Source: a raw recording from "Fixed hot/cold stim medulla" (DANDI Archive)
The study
The authors image live larval zebrafish by two-photon microscopy while the water flowing past them is warmed and cooled, to ask how neurons of the medulla represent hot and cold stimuli.

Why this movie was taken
It is one of many recordings. Optical planes through the hindbrain were filmed one after another, each during its own run of a similar temperature sequence, to sample neurons at different depths. This is plane index 14 of fish 91 (6 days post fertilisation, nac -/-; Elavl3-H2B:GCaMP6s), aimed at the medulla; neighbouring regions may be included. The calcium indicator is in neuronal nuclei: each small spot is a nucleus, brighter when its neuron is active. One grey panel, 0.893 µm per pixel, 0-1068 s, 171 frames, each a 6.3 s average, so faster events are blurred. Approximate temperatures: 24.5 °C at start; cooling 32-79 s to 19.4; warming 79-109 s to 24.6, 139-167 s to 29.8, and 195-224 s to 32.7 after a dip to 28.5; near 32 until 311 s; cooling to 19.1 by 414 s; warming 497-544 s to 24.2 and 627-664 s to 31.2; cooling 732-810 s to 25.7 and 870-925 s to 18.7; warming 971-1009 s to 27.4; cooling 1025-1052 s to 25.2; then warming. Contrast is fixed; motion and bleaching are uncorrected, the focal plane can drift, speckle is photon noise, and orientation may be rotated or mirrored.

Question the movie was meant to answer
Does the brightness of any nuclei change with water temperature, and if so, where, when and in which direction?

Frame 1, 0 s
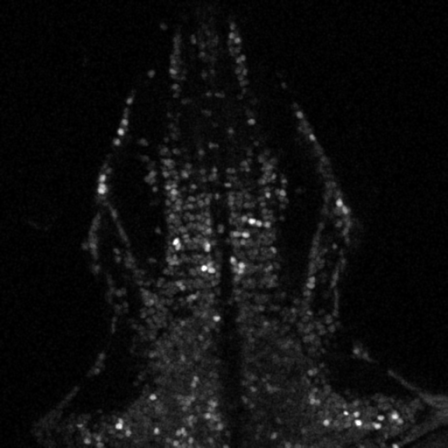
This is the hindbrain of a living larval zebrafish, probably with the medulla tapering toward the spinal cord at the narrow end and more rostral brain, perhaps cerebellum or neighbouring midbrain, at the broad end. Neurons form two halves flanking a dark midline, which is probably ventricle or a nucleus-poor raphe. Dark zones beside the cell columns may be neuropil, where axons and dendrites meet, or non-neural tissue; the thin outer strands of labelled cells are harder to identify.

In other larval zebrafish work, trigeminal and other somatosensory neurons detect water temperature and drive hindbrain circuits that encode its level or rate of change and help adjust swimming. When a neuron fires, calcium enters and reaches the nucleus, where H2B-GCaMP6s reports it slowly, over seconds. The coming ramps test for heating-on, cooling-on, or suppressed cells, and whether responses persist or adapt.

At about 24.5 °C, before the first ramp, most nuclei are dim, while a minority are bright: small clusters on both sides of the midline in mid-hindbrain, a short transverse row in one half, and scattered cells at the broad end. These neurons may be spontaneously active, but high indicator expression could look the same; one frame cannot assign temperature tuning.

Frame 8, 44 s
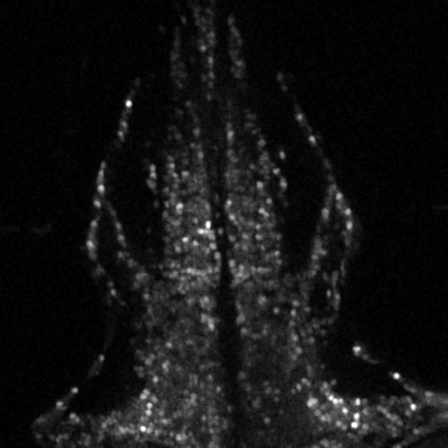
Neurons flanking the midline fire together before any temperature change, and then broad-end neurons probably begin to respond to cooling. At 6-13 s, with the water steady near 24.5 °C, medial nuclei on both sides of mid-hindbrain brighten to form two short columns; they fade in place by about 31 s. The plane shifts between 0 and 13 s, bringing some of them into view, but it is nearly steady while they fade, so firing really fell. Spontaneous or motor-related activity is likely; a response to the start of scanning is another guess, since hindbrain clusters in another recording of this fish were also active over its first 13 s. The transverse row dims over the same period, mostly as the plane changes.

At 44 s, about 12 s into cooling, many nuclei brighten together, most clearly lateral broad-end groups on both sides that began to rise at 38 s. Cold-activated input could recruit such bilateral populations, with nuclear calcium lagging firing. However, nuclei also look smeared and the outer strands brighten, so a movement, perhaps an attempted swim, may have shifted the tissue. Persistence through the ramp would favour a cooling response.

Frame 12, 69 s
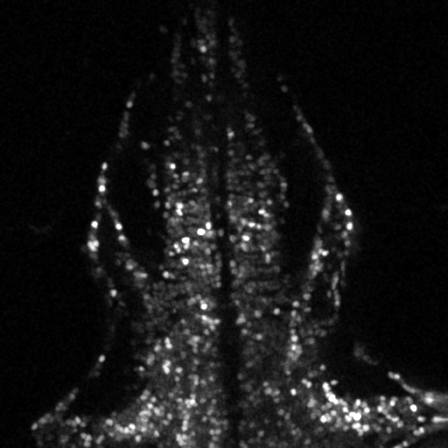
A subset of hindbrain and broad-end neurons is probably building up a response as the water continues to cool, while other neurons do not follow. The lateral broad-end groups on both sides brightened by 50 s and stayed bright. From 50 s more joined gradually: the four-cell transverse row in one half of mid-hindbrain, clusters across from it, small clusters farther toward the broad end, and a compact group in the lateral strand on one side, which about doubled in brightness by 69 s. Such staggered recruitment would fit neurons with different cold thresholds, or slow nuclear calcium accumulating during sustained firing. Because the ramp is still running, temperature level and cooling rate cannot be separated.

The smeared rows seen at 44 s nearer the broad end faded by 57 s, so their brightening was not a sustained cooling response; with the smear gone by 50 s, a brief movement and shift in plane is more likely. Focus is still drifting: one outer-strand cell faded away while new isolated nuclei appeared. Drift may therefore contribute to the gains, and reversal on warming would be a stronger test.

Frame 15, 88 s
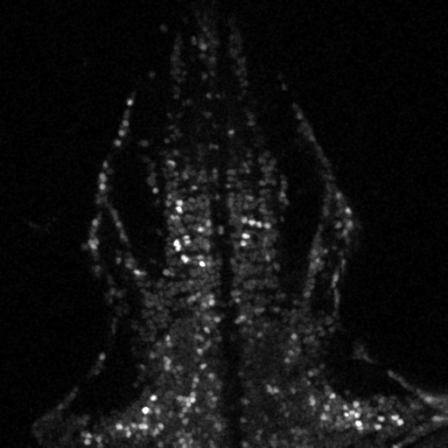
Many broad-end neurons are losing cold-driven activity as the water warms. The lateral broad-end groups stayed bright to 75 s, near the cold extreme, then dimmed sharply at 82 and 88 s, soon after warming began at 79 s. The compact lateral-strand group, brightest at 75 s, halved by 88 s. This is the reversal expected of cooling-on cells, with nuclear calcium clearing over several seconds. Weakly labelled nuclei and the outer strands dimmed too, and the set of visible cells changed, so drift contributes. However, recordings of this fish at two other depths show the same sharp fall at the same point in the sequence, which favours a real loss of firing.

A compact group in mid-hindbrain falls more slowly: clusters in both halves and the transverse row of four nuclei are now the brightest cells there. They had been gaining since the middle of the cooling, so warming did not start them. They resemble the clusters and row that were bright at 0 s, so the original plane may be returning as well.

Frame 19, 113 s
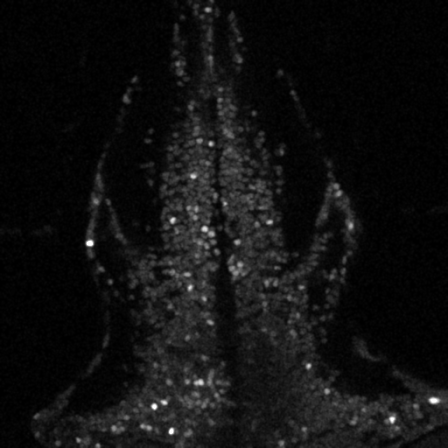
The mid-hindbrain neurons that were brightest near the cold extreme are quieting as the water warms, while a few broad-end neurons start to light up. By 94 s the clusters and four-cell row had dimmed in place while weakly lit neighbours kept their positions, which fits falling nuclear calcium better than sideways movement, though a small depth change could contribute. Cooling-driven firing that ends on warming and the end of a spontaneous bout both remain possible.

From 101 s the imaged tissue itself changes: densely packed nuclei fill both halves toward the narrow end, the midline gap narrows, and the outer strands change outline. The plane has probably moved to another depth, perhaps because warming shifts the sample or optics, so further loss of broad-end cells is weak evidence.

From 107 s a medial broad-end group in one half brightens, and at 113 s, just after warming stops, a single nucleus at the lateral broad end of the other half appears. Nuclei beside the midline, and one outer-strand cell, also brighten. All may be warming-activated or newly in focus.

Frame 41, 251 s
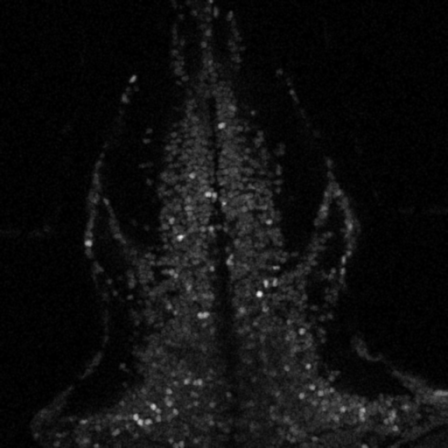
Hindbrain and broad-end neurons give brief, repeated responses around warming. The lateral broad-end nucleus that appeared at 113 s stays very bright through the 24.5 °C hold to 151 s, dims as warming resumes, and brightens again from 163 s and about 220-233 s, each time near the end of a ramp. The medial broad-end group in the other half also rises at 157-176 s. At 157 s nuclei smear throughout the tissue; other recordings of this fish blur during the same ramp, so a heat-evoked swim attempt is likely.

At 214 s, about two-thirds through the next ramp and near 31 °C, nuclei in both halves of mid-hindbrain and the broad end brighten within one frame, then mostly fade by 239 s. Recordings at two other depths show steps at about 163 and 214 s too, which supports a transient response to heating, or to swimming that heat evokes.

A few cells look more lasting. A single nucleus and the adjoining pair in one half, and a pair in the other, are bright at 251 s near 32 °C and suit heat-level coding. A midline nucleus toward the narrow end also persists, but was already lit at 182 s, before this ramp. Drift still contributes.

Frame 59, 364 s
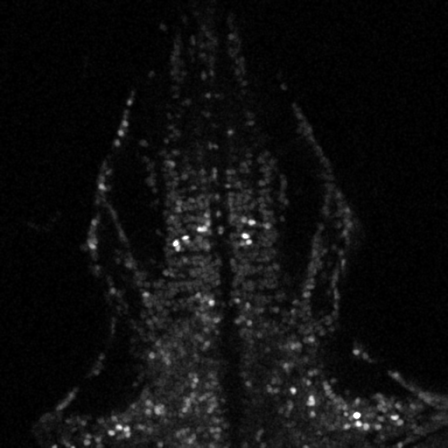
Cooling is probably driving a bilateral hindbrain population. At 327 s, 16 s into the ramp, few neurons are active. By 346 s nuclei brighten in both halves of mid-hindbrain, around the midline farther toward the broad end, and across the broad end. Several brighten in place among steady neighbours, so nuclear calcium probably rose. By 364 s the mid-hindbrain clusters and lateral broad-end groups are stronger, but packed nuclei have disappeared toward the narrow end, so a changing plane now contributes.

Similar clusters brightened late in the first cooling, favouring a cooling response over a chance bout, although they have also been active without cooling. If this ramp is steady, water is still near 25-28 °C, so these cells need not wait for cold below the starting temperature; they may signal falling temperature, or cooling relative to recent warmth.

The mid-hindbrain heat-level candidates at 251 s had faded by 270 s, still near 32 °C, so adaptation, spontaneous activity or drift now fits them better.

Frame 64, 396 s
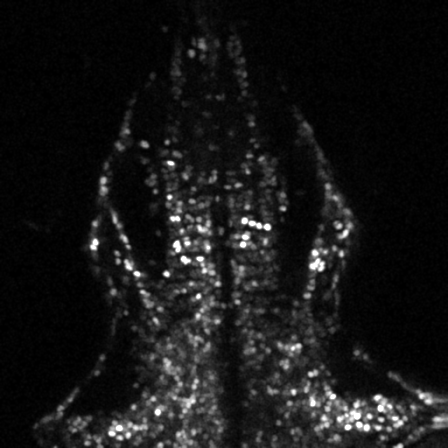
Cooling is recruiting a large population of hindbrain and broad-end neurons, in the strongest response so far. In mid-hindbrain, the transverse row of four nuclei in one half fills in by 377 s and keeps brightening in place, while clusters in the opposite half gain members through 396 s. The compact lateral-strand group emerges from about 377 s, as it did late in the first cooling, and the broad-end groups intensify most after 383 s. Between 390 and 396 s the rise is abrupt and widespread; a recording at another depth in this fish shows a similar step at 389 s, so it probably reflects a shared cold-driven burst and not focus alone. Many packed nuclei just beyond the four-cell row stay dim, so a general cold-induced increase in fluorescence is not enough to explain this.

The row and clusters also brightened late in the first cooling, which strengthens the cold interpretation. Under a steady ramp, water would fall from about 25 to 21 °C here; staggered recruitment could reflect different cold thresholds or slow nuclear calcium accumulation during sustained firing. Nuclei entering and leaving view toward the narrow end show that drift still adds to the gains.

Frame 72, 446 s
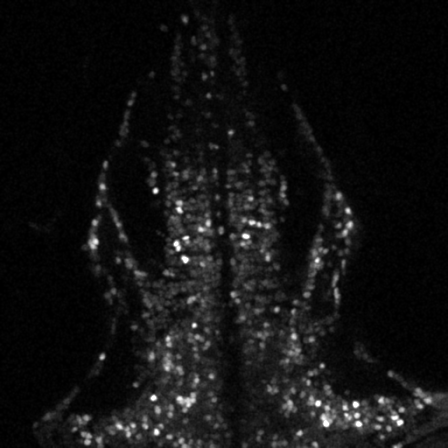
Much of the cooling-driven population begins to quiet as the ramp ends and keeps falling while the water stays near 19 °C, which fits cells that signal falling temperature or adapt to cold better than cells that report a steady cold level. Broad-end activity peaks at about 408 s, is already lower by 421-427 s and has lost about half its level by 446 s. The four-cell row and brightest clusters seem to hold through 427 s, but they are at the display's ceiling then, so their decline may also have started earlier; they dim visibly in place by 440 and 446 s. The compact lateral-strand group comes off its peak by 427 s and fades along with them. A recording at another depth in this fish also peaks late in this cooling and declines during the hold.

The decline is uneven: a few nuclei in the cluster opposite the row and scattered broad-end cells remain bright, perhaps more sustained cold cells, and one lateral mid-hindbrain nucleus lights up only at 440 s. Weakly lit neighbours keep their places, but different nuclei appear toward the narrow end, so drift still contributes.

The row's fading after the first cooling therefore need not have been caused by warming.

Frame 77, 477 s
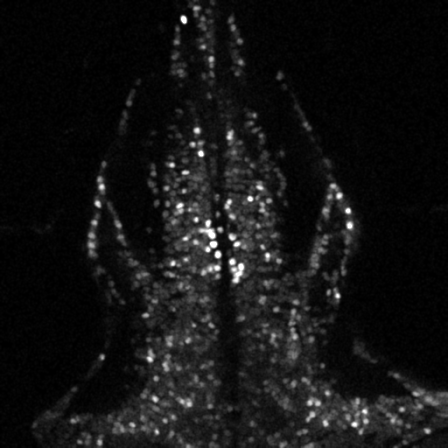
A bilateral group of neurons flanking the midline in mid-hindbrain fires abruptly, although the water is presumably still held near 19 °C and warming has not begun. These nuclei are already faintly visible by 452-459 s and strengthen a little by 465 s, partly as drift brings them into focus. At 471 s they jump together on both sides and stay bright at 477 s, while many packed neighbours remain dim, so a coordinated rise in nuclear calcium is more likely than drift alone. Other medial cells toward the narrow end brighten in the same step. No temperature change explains the timing. Nuclei in the same positions were active at 6-19 s, before any ramp, so cold is not required; a spontaneous or motor-related burst is plausible, perhaps involving reticulospinal or raphe neurons, though a delayed effect of sustained cold could still favour it.

The four-cell row has faded by 465 s, and the bright cells opposite it and many broad-end cells have largely dimmed too. This weakens my suggestion that they were sustained cold cells, though the changing plane contributes.

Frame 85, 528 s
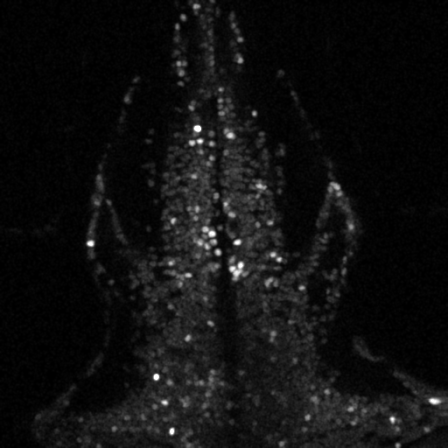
The midline group keeps firing through the end of the cold hold and then weakens unevenly as the water warms. Its nuclei stay bright on both sides from 477 to 509 s. That is longer than nuclear calcium from one brief burst would probably last, so my "burst" reading at 477 s now looks too short, and sustained or repeated firing fits better. By 528 s several members have dimmed, while a compact cluster on one side persists. Warming from 497 s may be withdrawing cold drive, but the onset during steady cold leaves spontaneous activity possible.

Many broad-end and outer-strand cells also dim between 509 and 528 s, but a lateral column of nuclei vanishes and new nuclei line the midline toward the narrow end. The plane shifted similarly during the first warming, so thermal displacement could mimic cooling-on cells switching off.

One broad-end nucleus, bright since 484 s, predates warming. Another nearby and one outer-strand cell brighten by 521 s, and are only tentative warming candidates.

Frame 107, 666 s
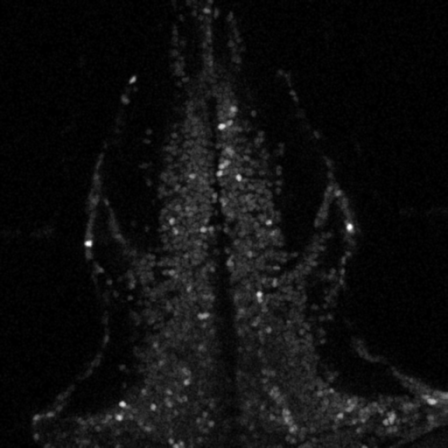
Broad-end neurons light up in sequence as warming ends and after it, while the midline group quiets. At 541 s, near 24 °C, a medial broad-end group in one half brightens together although the plane has barely changed, and it stays active to about 590 s. From 559 s the lateral broad-end nucleus in the other half, in the same place as the one bright at 113-151 s, comes on; its neighbours follow by 584 s and peak near 600 s. Both groups fade by 635 s. What looks like a switch between halves may therefore be two delayed responses to warming; slow spontaneous alternation is less likely but not excluded.

Midline nuclei are still bright on both sides at 553 s, though partly different cells are in focus, and those visible at 622 s are dimmer, so firing probably fell without a temperature change.

During the next warming, most nuclei are dim at 641 s, but the medial broad-end group briefly brightens again at 647-654 s, as it did late in the previous ramp. It fades by 660 s, when nuclei on the other side come into view, so drift contributes. By 666 s, near 31 °C, several medial nuclei toward the narrow end brighten in one half: possible heat-on cells, though again drift is plausible.

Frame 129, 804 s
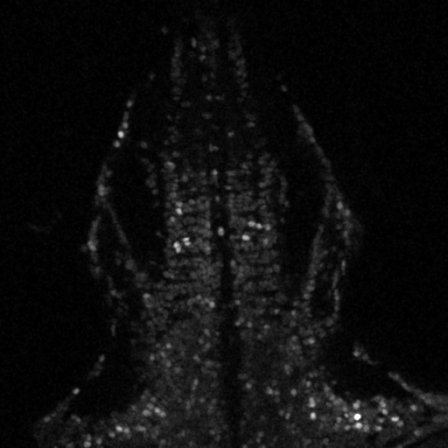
Renewed cooling probably recruits broad-end neurons first, and the mid-hindbrain clusters later. Before it, with the water presumably near 31 °C, several medial nuclei that brightened at 666 s fade by 691 s while packed neighbours stay in view. The lateral broad-end nucleus that followed earlier warmings brightens again at about 672-685 s, more weakly, after warming stopped at 664 s. A few bright cells persist to 710 s. The 666 s heat-on candidates therefore look transient, if heat-driven at all.

Broad-end nuclei in one half brighten by 760 s, about 28 s into cooling, and groups in both halves are bright by 804 s. A midline nucleus also stands out from 760 s. By 804 s, the transverse row and the clusters across from it are bright again, with the water still near 26 °C. This favours sensitivity to falling temperature, or to cold relative to recent warmth, over a fixed cold threshold.

However, the packed narrow-end nuclei vanish between 779 and 804 s: cooling probably returns the plane to the row's depth, so recurrence alone is weaker evidence than I implied, and the row is less than half as bright as in the large cooling. The row's earlier in-place brightening and dimming still supports real activity.

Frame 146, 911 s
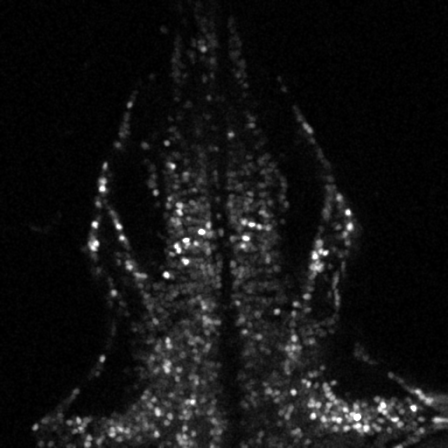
A widespread bilateral population responds to the second cooling step, after the first response had subsided while the water was presumably held near 25.7 °C. The four-cell row and opposite clusters remain visible at 823 s but dim largely in place by 842 s, again favouring falling temperature or adaptation over steady level. Midline nuclei then brighten modestly by 854 s. They also rose during the earlier cold hold, so a delayed post-cooling response is possible, but drift contributes.

Broad-end and outer-strand cells strengthen by 892 s, 22 s into cooling. By 911 s, near 20-21 °C if the ramp is steady, the row, clusters and compact lateral-strand group are bright, while many packed neighbours stay dim. A returning plane probably adds to the clusters' gain. The lateral-strand group fired in both earlier coolings to about 19 °C as well, but not during the slower, warmer cooling before 810 s, so it may need a colder level or faster cooling.

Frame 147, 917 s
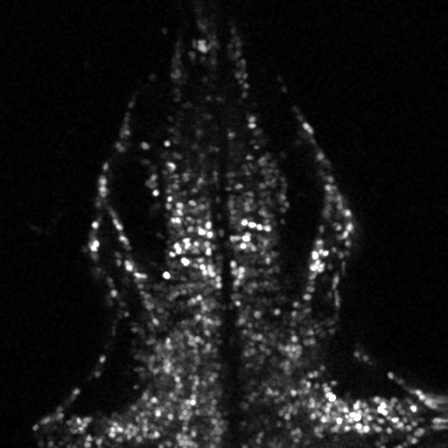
A widespread population fires together within a single 6 s frame, on top of the slower cooling response. Broad-end nuclei on both sides, the four-cell row, the opposite clusters and the lateral-strand group all strengthen at once, several to the display's ceiling. Paired medial clusters that were barely visible at 911 s are now bright on both sides, and a small cluster near the narrow end also brightens. Many packed neighbours stay in place and much dimmer, so nuclear calcium probably rose in selected cells.

This resembles the abrupt step at 396 s in the large cooling more than the one at 471 s, which was confined mostly to medial cells. A recording at another depth in this fish shows similar steps at 389 and 911 s, so late, strong cooling seems to trigger a shared burst repeatedly. If the ramp is steady, water is again near 19-20 °C here, though it was warmer at the 396 s step, so a fixed threshold is not shown. Premotor or arousal drive is a plausible guess. The medial neurons may be those active at 471 s, recruited here by cooling. A few isolated nuclei fade, so a slight focal shift contributes.

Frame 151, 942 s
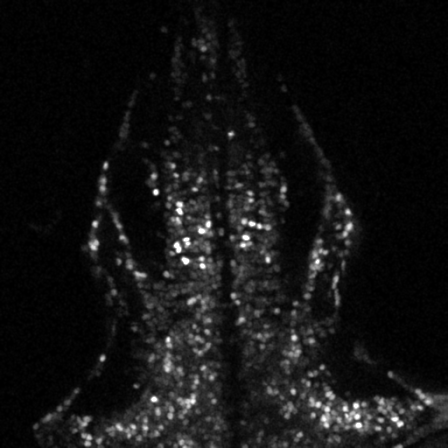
The midline neurons that fired together at 917 s quiet within about 20 s, while the cooling population declines more slowly now that the ramp has ended at 925 s. The medial pairs stay bright at 924 s, fade at 930 s and are nearly lost among their packed neighbours by 936 s. A single burst followed by slow clearing of nuclear calcium could explain this, unlike the prolonged firing after 471 s, so the two events may share cells but differ in drive.

The lateral-strand group and many broad-end cells in the same half also dim in place, mostly from 930 s. The four-cell row weakens, but several nuclei in the opposite clusters remain bright at 942 s. With water presumably near 19 °C, this again favours falling-temperature or adapting responses, with some more sustained cells.

A midline nucleus toward the narrow end and a few lateral mid-hindbrain nuclei brighten by 936-942 s, possibly as late cold responses. Outer-strand cells blur or vanish, so drift contributes.

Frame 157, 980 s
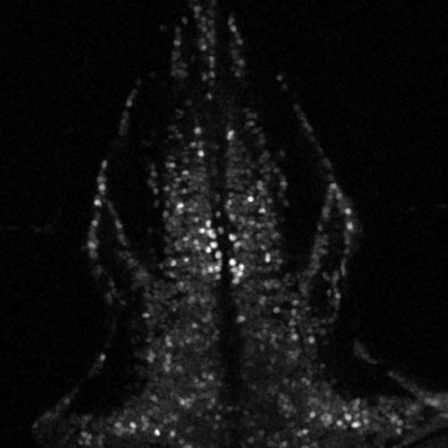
The midline group in mid-hindbrain fires together again as the earlier cooling population goes quiet. The four-cell row and opposite clusters dim largely in place between 949 and 967 s, while water is presumably still near 19 °C. Broad-end activity also subsides before warming, further supporting falling-temperature or adapting responses. Most cells I considered more sustained at 942 s have now faded.

Midline nuclei become faintly visible by 961 s and strengthen slightly by 974 s, partly through drift, then jump on both sides at 980 s, about 9 s into warming. Packed neighbours stay much dimmer, so nuclear calcium probably rose selectively. Warming could have triggered this, but the 471 s step needed none, and nuclei in the same positions were active at the start of the recording. Both later steps followed the end of strong cooling by about 55 s, but two matches could be coincidence: at another depth in this fish, other hindbrain clusters stepped up about 33 s after the large cooling and showed no matching step after the second. Spontaneous or motor-related bursts therefore remain as likely as a delayed cold response. Medial cells toward the narrow end also brighten, but newly visible nuclei there show a changing plane.

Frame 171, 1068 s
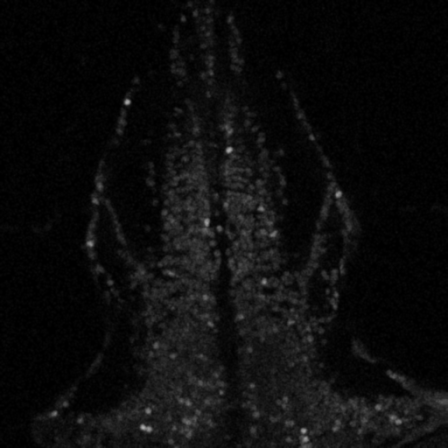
Warming again activates two broad-end groups in turn, while the midline group falls silent and most of the hindbrain quiets. The midline nuclei dim in place by 993 s, and the plane has shifted by 1005 s. When they return to view at 1055-1068 s they remain dim, so the synchronous rise at 980 s was probably a brief burst.

The medial broad-end group in one half brightens at 999 s, before warming ends at 1009 s, stays active to about 1031 s and fades by 1049 s. It behaved similarly near the end of the warmings at 107, 541 and 647 s, although at 107 and 999 s the plane was also changing. At 1018 s nuclei smear, perhaps during an attempted swim. In the other half, the lateral broad-end nucleus comes on at 1018-1024 s, neighbours join by 1037 s, and they largely fade by 1055 s. The nucleus was dark at 1005-1012 s in nearly the same plane and leads the cooling at 1025 s, so a delayed response to warming, as after 109 and 544 s, fits better than cooling.

The row and opposite clusters are not clearly recruited by this small, warm cooling step. Across the movie, repeated responses to larger coolings are the strongest temperature signal; these broad-end cells are the best candidates for a repeated warming response.

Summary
Larval zebrafish sense water temperature and use brainstem circuits, among others, to adjust swimming (PMC12151342); here nuclear GCaMP6s reports hindbrain firing, slowed by seconds. At 0 s, near 24.5 °C, paired clusters and a four-cell transverse row in mid-hindbrain were already bright, so they can be active without cooling. The row and opposite clusters brightened through the first cooling (50-88 s), strongly during the large cooling (346-427 s), weakly by 804 s, and strongly again by 911 s. Broad-end neurons on both sides followed a similar course. In the large cooling their activity peaked near the end of the ramp and halved by 446 s with the water still cold, which suggests sensitivity to falling temperature, or adaptation. Abrupt, widespread steps at 396 and 917 s came late in strong coolings.

Midline neurons rose together at 6, 471, 917 and 980 s; the 471 s episode lasted beyond 509 s, the others were brief. Around warming, small broad-end groups lit up repeatedly. By 1068 s most neurons were quiet. The focal plane shifted repeatedly, often alongside temperature.

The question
Yes for cooling, probably for warming. With cooling, the mid-hindbrain row and opposite clusters, a lateral-strand group, and broad-end groups on both sides brighten; they fade during cold holds or on warming, so steady cold level fits poorly. Recordings at two other depths in the same fish also rise with the three strong coolings and fall sharply at 82-88 s, as the first ends, which argues against drift as the sole cause. Drift still matters: the row was bright at 0 s, and cooling tends to return its plane to focus.

With warming, a medial broad-end group in one half brightens late in several ramps (107, 541, 647, 999 s), and a lateral broad-end nucleus in the other comes on after warming (113-151, 559-622, 1018-1049 s; more weakly after 163, 220 and 672 s). At 541-560 and 1005-1024 s the plane was similar before and after they lit, so these are the better-controlled cases. A broader step at 214 s has counterparts in the two other recordings. Heat-level cells and lasting suppression by heat remain unproven.

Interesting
1. Midline neurons on both sides rise together (6, 471, 917, 980 s), once before any ramp. They may share premotor, raphe or arousal drive. I am fairly confident of the synchrony, but not of cell identity or trigger; at another depth, other clusters stepped up at 452 s, so a fixed delay after cooling is not supported. Faster imaging with tail recording and reticulospinal or serotonergic markers would test this.

2. A compact group in one lateral strand fires in all three coolings to about 19 °C (63-82, 377-446 and 905-949 s), but not in the slower, warmer cooling to 25.7 °C. It may need deeper cold or faster cooling. Confidence is moderate, because the plane differs somewhat. Volumetric imaging with rate and end temperature varied independently would separate these.

3. The lateral broad-end nucleus comes on within about 15 s of a ramp's end, stays on while the water is held near 24-25 °C, and goes dark when warming resumes (157 and 635 s). It could signal recovery from cold, or rebound after suppression. Confidence is moderate for the recurrence and low for the mechanism. Repeated warm steps from different starting temperatures, with an activity-independent nuclear marker to control depth, would test it.

